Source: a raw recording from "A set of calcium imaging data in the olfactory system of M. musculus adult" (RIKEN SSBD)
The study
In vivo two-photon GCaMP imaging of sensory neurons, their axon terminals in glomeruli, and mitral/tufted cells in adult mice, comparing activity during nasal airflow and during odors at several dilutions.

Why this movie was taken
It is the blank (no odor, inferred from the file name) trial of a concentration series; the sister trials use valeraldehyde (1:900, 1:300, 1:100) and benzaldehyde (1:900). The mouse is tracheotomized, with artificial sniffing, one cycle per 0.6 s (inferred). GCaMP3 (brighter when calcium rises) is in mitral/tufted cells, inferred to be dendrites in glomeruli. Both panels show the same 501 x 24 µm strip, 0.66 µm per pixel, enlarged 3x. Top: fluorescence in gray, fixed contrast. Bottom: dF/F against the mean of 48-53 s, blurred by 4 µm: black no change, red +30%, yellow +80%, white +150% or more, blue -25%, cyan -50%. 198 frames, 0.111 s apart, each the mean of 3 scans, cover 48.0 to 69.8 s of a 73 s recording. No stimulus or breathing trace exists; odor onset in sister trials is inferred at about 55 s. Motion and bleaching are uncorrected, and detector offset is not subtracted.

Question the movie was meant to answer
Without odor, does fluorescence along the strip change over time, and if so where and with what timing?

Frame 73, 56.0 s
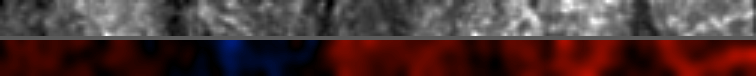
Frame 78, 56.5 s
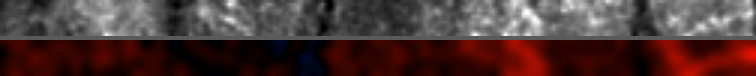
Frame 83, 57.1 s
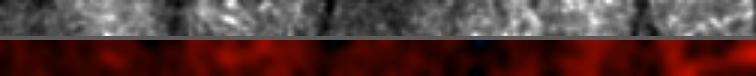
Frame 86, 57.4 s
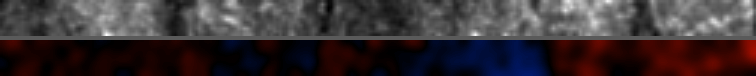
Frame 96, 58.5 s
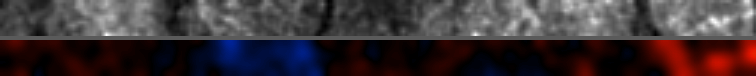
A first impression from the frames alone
A glomerulus in the blank trial holds a sustained elevation for the same seconds as the sister trials' odor period. Seen: mitral/tufted dendrites here are near baseline until 55.3 s, climb from 55.4-56.0 s, stay raised with a sniff-length ripple (about 7-20%), and fade by about 62-63 s. They do not repeat this afterwards. The notes record that the same tuft is the most strongly driven by 1:900 valeraldehyde and holds a similar elevation with weak benzaldehyde. Inference: trace odor, a flow or humidity change at the valve, or a learned or state-dependent response. If it is a flow response, part of the weak-odor response in the sister trials would be mechanical, so the concentration curve would start from a false floor. A chance slow fluctuation remains possible with one trial.

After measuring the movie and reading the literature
One glomerulus brightens during the "no-odor" trial
In the single available trial labelled as having no odor, one of seven imaged regions of a mouse's smell center brightened by about 12% for almost the same seconds as in an odor trial, so some cue probably reached the animal, but whether it was a trace of smell or a change in air is untested.

Untested first: what caused it. There is one blank, and no valve, flow or odor-sensor record.

Seen: in the 1 of 1 blank available, mitral/tufted dendrites of one region of seven (T6) leave a quiet baseline just after 55 s, rise fully on the second sniff, hold about +12% with a fourfold larger sniff ripple, and have half-fallen by 61.6 s. The two leftmost regions rise 3-4% over the same seconds. The signal fills T6, follows its structure, and is not explained by image shift, light or display. Averaging and blur could not create it. The first 48 s of the recording are not shown.

The timing is the finding. T6 with weak benzaldehyde half-rises and half-falls within one frame of the blank, at about 1.5 times the size. Valeraldehyde drives T6 6.5-13 times more. In 40.8 s of T6 outside the odor period, across five movies, nothing similar occurs. I therefore hold, at about 85%, that some cue tied to the stimulus window acted in this trial. Chance remains possible: neighbor T5 makes a similar unlocked bump.

The cause is inferred. A trace chemical is my leading guess (about 50%): the rise resembles a weak odor response, builds over two sniffs and ends promptly, and T6 is so sensitive to valeraldehyde that a small leak might suffice. Several measurements go against or fail to help it. The strip profile resembles valeraldehyde 1:900 (r .88), but only because T5 and T6 rise; without them r is .12, and it is -.76 and -.90 for the stronger dilutions. T6's sniff phase is not advanced as it is with either odor. File numbers place the blank before the valeraldehyde trials. A change in flow, humidity or temperature (about 28%) fits the first-sniff transient in T3 and T4 and the unshifted phase. But T3 and T4 show no increase of sniff amplitude during the window; T4 is slightly lower.

The reader's observation is right. Of its explanations, a stimulus-locked cue is supported, a flow response is possible but unshown, and a learned response is untested. The 'false floor' warning holds in size for one comparison: the blank is about two thirds of T6's benzaldehyde response, and about a tenth of its valeraldehyde 1:900 response.

Residual odor and clean-air responses are known hazards; the nearest opened paper is PMC6597857. What is left is one clear example, useful as a caution for reusing these files. The likely source paper could not be read. Deciding test: other blanks in trial order, and a switched empty line with odor and flow sensors.

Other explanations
1. Flow, pressure, humidity or temperature change at the valve, about 28%. For: first-sniff transient in 2 of 7 regions (T3, T4); T6's unshifted sniff phase in the blank; T0/T1 rise in all trials; glomerulus-specific airflow responses are in print. Against: T6 has almost no sniff ripple before; T6 builds after, not with, the transient. The strongly sniff-locked tufts do not show a clear sustained flow effect: T3 .046/.050/.044 and T4 .077/.069/.084 (pre/on/post). T4 is slightly lower during the window (CI .063-.074 against .071-.084 and .077-.091), so this argues against increased flow but allows a small decrease. Humidity and temperature are untested.
2. Chance slow fluctuation, about 12%. For: n = 1; T5 makes a similar bump at 60-62.5 s and T2 flickers. Against: T6's quiet record (0 of 40.8 s) and its match at both ends.
3. Mislabelled or solvent-only trial, about 7% (labels are inferred from file names).
4. Learned or state-dependent response, about 2%. Tracheotomy with artificial sniffing makes a sniff change unlikely; nothing here tests it.
5. Motion, bleaching, light or display artefact, <1%.

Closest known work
Nearest opened: PMC6597857 (passages). Same: artificial inhalation, two-photon mouse M/T imaging; small transients attributed to incomplete odorant clearance; clean-air responses in 22 of 231 superficial tufted and 0 of 89 mitral cells. Differs: the residual response follows an odor. Left as new here: one blank with an odor-window onset and offset in one glomerulus.
PMC7378796 (opened): flushes lines against contamination and matches exchange flow against a tactile cue; no such blank shown in the passages read.
PMC5719977 (opened): separate tubing per odor; blank used for thresholds.
PMC9352350 (opened): empty and solvent controls, washing against contamination.
PMC7335155 (opened): dose curves fitted with a blank baseline term, close to the 'false floor' point.
PMC13116878 (opened): reports earlier work with airflow responses in about 50% of OSN and 80% of mitral-dendrite glomeruli.
PMC12506969 (opened): airflow discrimination; cites that M/T phase is unchanged across flow rates but shifted by odor.
PMC3027679 (opened): rat M/T cells follow deodorised airflow.
Abstract only: PMC8691435 (honey bee air pulses), PMC4010734 (learned context). PMC6596515 could not be opened.

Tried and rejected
Motion, focus and light artefact: rejected.
My earlier reading that the strip profile points to valeraldehyde: withdrawn, because r falls to .12 without T5 and T6. The circular-shift test (0% of shifts) was also met by Val300 and treats smooth neighboring pixels as data.
Increased sustained flow: not supported by T3/T4; a small decrease is not excluded. The same fit does detect T6's fourfold ripple change.
Benzaldehyde trace: not supported, since T4 is silent.
Steady residue in the nose: not supported, since T6 is flat before and after in the blank. T6's baseline ripple is larger in the valeraldehyde trials (.029-.043, against .006-.012 in blank and Bz900), which may reflect residue there; untested.
Brightness to order trials: not used, contrast is per movie (inferred).
Could not be run: other blanks, trial order, PID and flow traces.

